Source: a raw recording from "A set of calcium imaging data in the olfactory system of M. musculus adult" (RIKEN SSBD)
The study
The authors use in vivo two-photon GCaMP imaging at several levels of the adult mouse olfactory system, comparing activity during nasal airflow (natural breathing, artificial sniffing or continuous flow) and during odors at several dilutions.

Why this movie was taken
It is one trial of many, not chosen for what it shows, in a series with periodic or continuous airflow. It films olfactory bulb mitral/tufted cells (dendrites in glomeruli, inferred); the GCaMP variant is not recorded. Odor 'Hex' (hexanoic acid or hexanal) 1:100 and periodic airflow, one artificial sniff per 0.6 s, are inferred. Stimulus and breathing traces are absent; odor onset at about 54 s is inferred from other sampled trials in the series. Both panels show the same 509 x 24 µm strip, 0.66 µm per pixel. Top: gray fluorescence, lightly smoothed. Bottom: dF/F against the 47-52 s mean, blurred by 4 µm: black no change, red +30%, yellow +80%, white +150% or more, blue -25%, cyan -50%. 207 frames, each a mean of 3 scans, 0.106 s apart, cover 47.0-68.8 s of a 76 s recording. Detector offset is not subtracted; motion and bleaching are uncorrected.

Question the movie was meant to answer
Does fluorescence in this strip change with the sniff cycle or around the inferred odor time, and if so where, when and in which direction?

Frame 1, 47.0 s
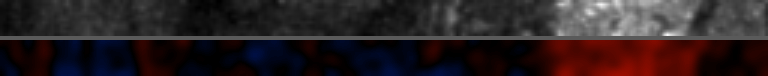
The strip crosses the input layer of the olfactory bulb, where mitral and tufted cells probably spread their apical dendritic tufts inside glomeruli. Each glomerulus collects axons from sensory neurons that express one odorant receptor. Those axons release glutamate onto the tufts, and the resulting depolarization and spikes let calcium in, which GCaMP reports as brighter fluorescence. Periglomerular and short-axon cells can inhibit the same tufts, so a glomerulus may also dim. From other work, airflow alone can drive some glomeruli, because sensory neurons respond to mechanical pressure as well as odor (PMC13116878), and each sniff can time the bulb's output. This trial probes how an artificial sniff every 0.6 s, and then a hexyl odor expected near 54 s, shape that activity.

At present, before the expected odor, one territory about 90–100 µm wide, the size of a glomerulus, dominates: its dendrites are the brightest and sit roughly 13% above their own 47–52 s mean. A dark gap separates it from a moderately bright neighbour that stays near its mean, while the dim remainder shows only weak, patchy deviations. The active glomerulus is therefore probably in a calcium-high moment, from a sniff-driven or spontaneous burst; one frame cannot distinguish these from slow drift or bleaching.

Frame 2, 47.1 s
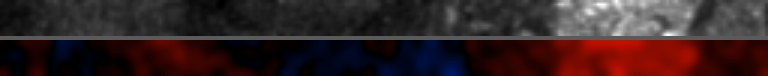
The dendrites of the bright glomerulus appear to gain more calcium over this 0.1 s, from about 13% to 18% above their mean. The rise covers nearly the whole territory and stops fairly sharply at its edge with the dim tissue, as expected if its mitral and tufted cells share one sensory input and excite each other through glutamate spillover and gap junctions, known from other work. Fresh input from an artificial sniff is a plausible trigger, but a spontaneous burst fits equally well, and one step could still be frame-to-frame variation. The fine processes stay in place, so sideways movement does not explain the gain.

The neighbour beyond the dark gap rises only weakly, to about 6%, and the gap rises with it, so either its own input or scattered light could be responsible. In the dim remainder most patches change sign and place, which suggests noise rather than inhibition; one about 60 µm wide gains about 6%, and only repetition would tell whether it is a faint glomerulus.

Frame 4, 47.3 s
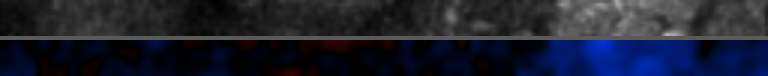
The bright glomerulus is clearing calcium: over about 0.2 s its mitral and tufted dendrites fall from about 18% above their mean to about 13% below it, passing close to the mean halfway. The whole territory falls together, as expected if the cells' shared excitatory drive ended. Calcium entry has probably dropped, letting pumps and buffers take over, perhaps helped by periglomerular inhibition. The value below the mean need not signal inhibition, because that mean includes the active moments.

So fast a reversal rules out drift or bleaching as its main cause. The fine processes dim largely in place, arguing against sideways movement, although an axial shift remains possible. A fall within a third of a sniff cycle would suit sniff-locked activity, but only repetition can show that.

The neighbour also dips, more weakly. The 60 µm patch in the dim region stayed about 7% above its mean through 47.2 s before fading, one frame behind the bright glomerulus, so it may be a faint glomerulus with its own input rather than noise.

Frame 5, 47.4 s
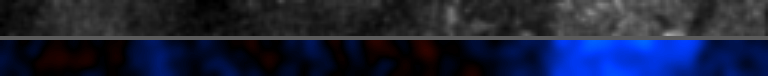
The bright glomerulus keeps clearing calcium: its mitral and tufted dendrites drop from about 13% to roughly 23% below their mean. All parts of the territory move together, within a few percent of each other at 47.3 s and again now, and it ends abruptly at its borders. That uniformity strengthens the case for one glomerulus losing a common excitatory drive.

Fluorescence has fallen for about 0.3 s since 47.1 s, half of the inferred 0.6 s sniff cycle. If sniffs pace this glomerulus, it should soon refill, peaking near 47.7 s. The speed would suit a fast GCaMP following calcium extrusion, and periglomerular inhibition could contribute without being needed.

The neighbour beyond the gap stays only about 7% below its mean, which argues against a large brightness loss across the whole strip. The dim 60 µm patch has sunk to about 5% below its mean, while the rest of the dim region shows weak, shifting patches with no clear response.

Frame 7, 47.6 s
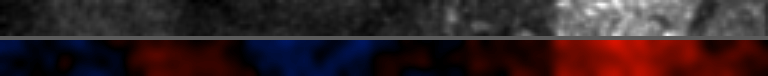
The bright glomerulus is refilling with calcium, as the sniff-paced reading predicted. Its mitral and tufted dendrites climb from about 23% below their mean to about 5% below it in 0.1 s, then to roughly 18% above it 0.1 s later. The rise is steeper than the preceding fall, as expected if a fresh volley of sensory glutamate opens calcium entry faster than extrusion and GCaMP unbinding can reverse it. The fine processes brighten in place, so sideways movement is an unlikely cause.

This second rise comes about half a second after the 47.1 s high and well before the expected odor. That favors airflow-driven input over an isolated burst, though one repeat cannot exclude a spontaneous rhythm or cyclic axial motion.

The neighbour rises too, by roughly 8% above its mean, so it may share the rhythm weakly or catch scattered light. In the dim region, a patch up to about 80 µm wide, which includes the 60 µm one raised at 47.1–47.2 s, is about 7% up again after its dip, while the next one stays low; it too could be an airflow-driven glomerulus, but needs more cycles.

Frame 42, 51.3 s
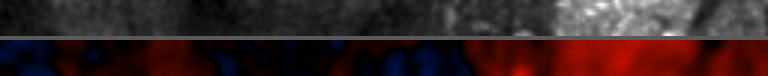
The bright glomerulus is still cycling, now about 3.6 s or six sniffs later and still before the expected odor. Its mitral and tufted dendrites fall from about 21% above their mean to roughly 25% below in 0.3 s, then refill in about 0.2 s. The highs repeat every 0.6 s from 47.1 to 51.2 s, which suits one sensory volley per sniff. That makes an isolated burst unlikely, and the similar highs give no sign of strong adaptation, bleaching or drift. Without a breathing trace, sniff-driven input remains an inference. Fine processes shift by far less than a micrometre, although axial motion could contribute.

The neighbour follows in phase at just under half the amplitude. The intervening gap swings by nearly as large a fraction as the neighbour, so scattered light could carry part of that rhythm and separate input is not yet shown.

Two dim territories join in weakly. The 60–80 µm patch rises and falls by about 6% on nearly every cycle, about 0.05 s behind the bright glomerulus and some 200 µm from it, so it probably is a weakly airflow-driven glomerulus. A wider territory next to it swings by only about 3% and peaks about 0.2 s later, so sniff timing probably differs between glomeruli. At the far end of the strip another patch brightens in isolated bursts at 48.2 and 50.6 s, off the sniff rhythm, perhaps spontaneously.

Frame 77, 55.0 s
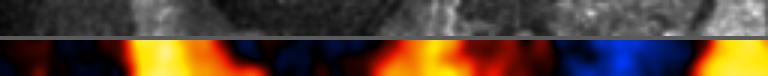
The bulb has switched from airflow-timed cycling to an odor-like response, with several glomeruli recruited at different latencies. At 54.6 s, close to the inferred odor onset, the neighbour beyond the dark gap and the 60–80 µm dim glomerulus, until now only weakly airflow-driven, fill with calcium. By 54.7 s they reach nearly 150% and about 95% above their means. A third, between that dim glomerulus and the bright one, showed no clear airflow rhythm; it starts 0.1 s later and climbs to about 70% by 54.9 s. The tissue between the third and the bright glomerulus, with its compact bodies, also rises from 54.6 s, by about 20–30%. Different receptor sensitivities probably set these delays. By 55.0 s all of them are already declining, the third least.

The bright glomerulus responds oppositely: after an ordinary trough near 24% below its mean, its refill stops near the mean instead of at 15–20%, then falls again. Lateral inhibition through periglomerular or short-axon cells could blunt its airflow drive; weaker sensory input could too, since in other work suppressed mitral/tufted calcium was nearly always accompanied by reduced glutamate input (PMC8059884). These opposite, sharply bounded changes make a common motion artifact unlikely, and the neighbour's independent activation supports separate input.

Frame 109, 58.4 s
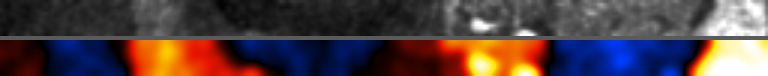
The odor response has settled into pulses about 0.6 s apart, with glomeruli diverging in strength and timing. Each pulse probably follows a sniff, though pulsed odor delivery could pace it equally. The neighbour still cycles strongly: its dendrites fall from about 140% to about 45% over 0.4 s, then refill within 0.2 s. Its decline at 55.0 s was therefore mostly one phase of this cycle, not adaptation. It now peaks about 0.1 s ahead of the bright glomerulus, with which it moved in step before odor. The weakly airflow-driven dim glomerulus peaks near 55% rather than 95%, about 0.1 s after the neighbour. The third has fallen from about 70% to about 20% at its peaks. Receptor adaptation or inhibition could explain these declines.

The tissue beyond the third has become a strong responder over 55.4–56.6 s, pulsing between about 10% and 60%, probably as a further glomerulus or its shell of cells. Two compact bodies inside it, which began rising at odor onset, now peak above 100%. One is teardrop-shaped, about 10–15 µm across, suggesting somata of external tufted or other juxtaglomerular cells. They pulse with the neighbour, yet stay bright through its troughs, probably because somata clear calcium slowly.

The bright glomerulus still cycles, but only between about 8% and 34% below its mean. Its peaks fell far more than its troughs, suggesting that inhibition or weaker sensory input has reduced each sniff's drive. At the far end of the strip, the burst-prone territory flares to about 25% at 55.3 and 56.4 s but not on every pulse.

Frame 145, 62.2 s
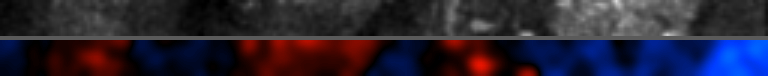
The bulb has left its odor state, probably because the odor has ended, while airflow continues to pace the bright glomerulus. The neighbour gives its last odor pulse at 60.2 s and falls below its mean by 60.9 s; over the same second the bright glomerulus's peaks begin climbing, from about 10% below its mean to 14% above by 62.0 s. Its mitral and tufted dendrites again swing between that level and about 25% below, close to the pre-odor range. The earlier dampening was therefore reversible, as expected if lateral inhibition lifted or sensory drive recovered.

The neighbour, driven hardest by the odor, now sits about 25–28% below its mean with only a trace of its former sniff cycle. The bright glomerulus's recovery argues against lost airflow or strip-wide bleaching, and because the neighbour's rhythm shrank while the bright one's returned, most of its pre-odor cycle was its own and not scattered light. Adapted sensory neurons, lingering local inhibition or a calcium-activated potassium current could depress it. The dim glomerulus that joined the odor response and the third one have returned to slightly below their means. At their centres the compact bodies retain about 20–30% elevation with little pulsing, while the tissue between them is already near its mean, which supports slow somatic clearance.

Two other dim territories, slightly suppressed at 58.4 s, now rise about 10–15% on each cycle, mostly as the bright glomerulus falls. In the nearer one this enlarges a weak late-phase rhythm that was present before the odor.

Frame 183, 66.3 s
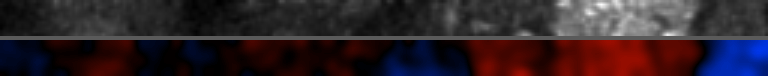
The bulb is back to airflow-timed activity, but the odor has left one glomerulus depressed. Beyond the dark gap, the strongly recruited neighbour still sits about 17–24% below its mean, with only a faint sniff cycle in step with the bright glomerulus. Meanwhile the bright glomerulus swings from about 15% above its mean to 26% below and back within roughly 0.6 s. So the neighbour's depression outlasts the odor response by seconds and recovers only slightly. That suits adapted sensory neurons, lingering presynaptic inhibition of their terminals or a slow postsynaptic change; fluorescence alone cannot separate them.

The compact bodies lost most of their remaining elevation by about 64.4 s, as expected if their somata extruded calcium slowly after the odor. They and the tissue around them now rise weakly with the bright glomerulus, as they did before the odor.

The two dim territories again rise 10–15% as the bright glomerulus falls, then return near their means as it refills. They peak together, about 0.2–0.25 s after the bright glomerulus, on most cycles since the odor ended. This repetition, with their fairly sharp borders, makes a real late-phase rhythm likely. They may receive delayed or inhibition-shaped sniff input, or a rebound after odor, though cyclic axial motion could contribute.

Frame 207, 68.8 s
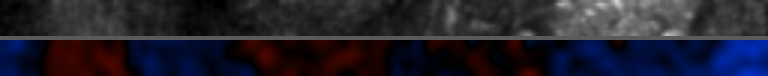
Airflow still paces the bulb about 14 s after the inferred odor onset, and glomeruli take their turns within one roughly 0.6 s cycle. The bright glomerulus clears calcium from near its mean at 68.2 s to about 27% below at 68.4 s, refills to about 13% above by 68.6 s, and is falling again at 68.8 s.

The nearer dim territory peaks at about 12% above its mean at 68.3–68.4 s, in the bright glomerulus's trough. The farther one barely rises in that cycle, after a large burst of nearly 30% at 66.5 s and a smaller one at 67.7 s that also fell near the bright glomerulus's troughs; it is rising again at 68.8 s. Its output is thus less regular than the nearer one's, but across cycles the two peak at about the same late phase. These glomeruli probably share a longer sniff latency, set by receptor sensitivity or inhibition, although axial motion could still contribute.

The odor-recruited neighbour remains about 12–23% below its mean and dips and recovers weakly with the bright glomerulus. Its mean is creeping up and its swing has grown to a little over a third of its pre-odor size, so some airflow drive is probably returning.

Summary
Odorant-receptor neurons release glutamate onto mitral and tufted dendrites in glomeruli. Depolarization admits calcium, which GCaMP reports, while extrusion and local inhibition bring it down. From 47.0 s, the bright glomerulus cycled between about 15–20% above and 22–26% below its mean every 0.6 s, with its neighbour following in phase at just under half the size. A dim glomerulus about 200 µm away followed weakly, and a wider dim territory more weakly still, about 0.2 s later.

At 54.6 s the neighbour, that weakly driven dim glomerulus and the tissue around the compact bodies began filling with calcium; a third glomerulus started 0.1 s later, and the bright glomerulus's peaks sank below its mean. Around the compact bodies, two weaker pulses were followed, from about 55.9 s, by eight stronger ones about 0.6 s apart, the last at 60.2 s.

By 62 s the bright glomerulus had nearly regained its swing, but the neighbour was depressed and stayed about 12–28% below its mean to 68.8 s. Two dim territories then rose together at a late phase of the cycle. Receptor tuning, adaptation and inhibition probably shape these differences.

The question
Yes, fluorescence changes clearly with a sniff-like rhythm and around the inferred odor time, although no stimulus or breathing trace confirms either cause directly. Before odor, the bright glomerulus rises and falls every 0.6 s, with its neighbour and a dim glomerulus in step and weaker. In two trials of the same strip with continuous airflow this rhythm disappears (about 1% or less, within noise), whereas the other periodic trial repeats it, so periodic airflow very probably drives it. From 54.6 s the neighbour, dim glomerulus, third glomerulus and compact-body tissue increase, while the bright glomerulus decreases. That increase pulses every 0.6 s until 60.2 s; because it also pulses under continuous airflow, its pacing may come from pulsed odor as well as sniffs. Afterwards the bright glomerulus recovers and the neighbour falls below its mean. Opposite, bounded changes argue against common motion or bleaching; airflow-linked axial motion could still affect the smallest cycles. Percentages in dim tissue are underestimates, since detector offset was not removed.

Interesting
1. The most strongly recruited neighbour stays depressed for at least 8 s, while the bright glomerulus recovers. The same depression follows the odor in all three other trials examined, with periodic or continuous airflow, so it does not depend on the sniff pattern. Receptor adaptation, presynaptic inhibition or a slow potassium current could do this. I am confident of the depression, not of its cause. Imaging sensory terminals and blocking GABA-B receptors, over several concentrations, would separate these.

2. Two dim territories peak about 0.2–0.25 s after the bright glomerulus and nearly together. The nearer one did so before odor too; after it, its rhythm roughly doubles, also in the other periodic trial, and no such rhythm stands out from noise before or after odor under continuous flow. A longer sniff latency or a rebound from odor-time suppression could explain this. Confidence in the rhythm is fairly high, in its cause low. Cycle-averaging against a flow trace, varying sniff period and monitoring axial motion would test it.

3. The compact bodies build up over about four pulses and clear more slowly than the tissue beside them, which is near baseline by about 61 s while the bodies take until about 64 s. Tufted or juxtaglomerular somata could integrate calcium across pulses; in other work odor-responsive juxtaglomerular cells cluster within about 20 µm of their glomerulus (PMC3578271). The slower clearance is fairly certain, the identity is not. Cell-type-specific GCaMP and axial stacks would test it.

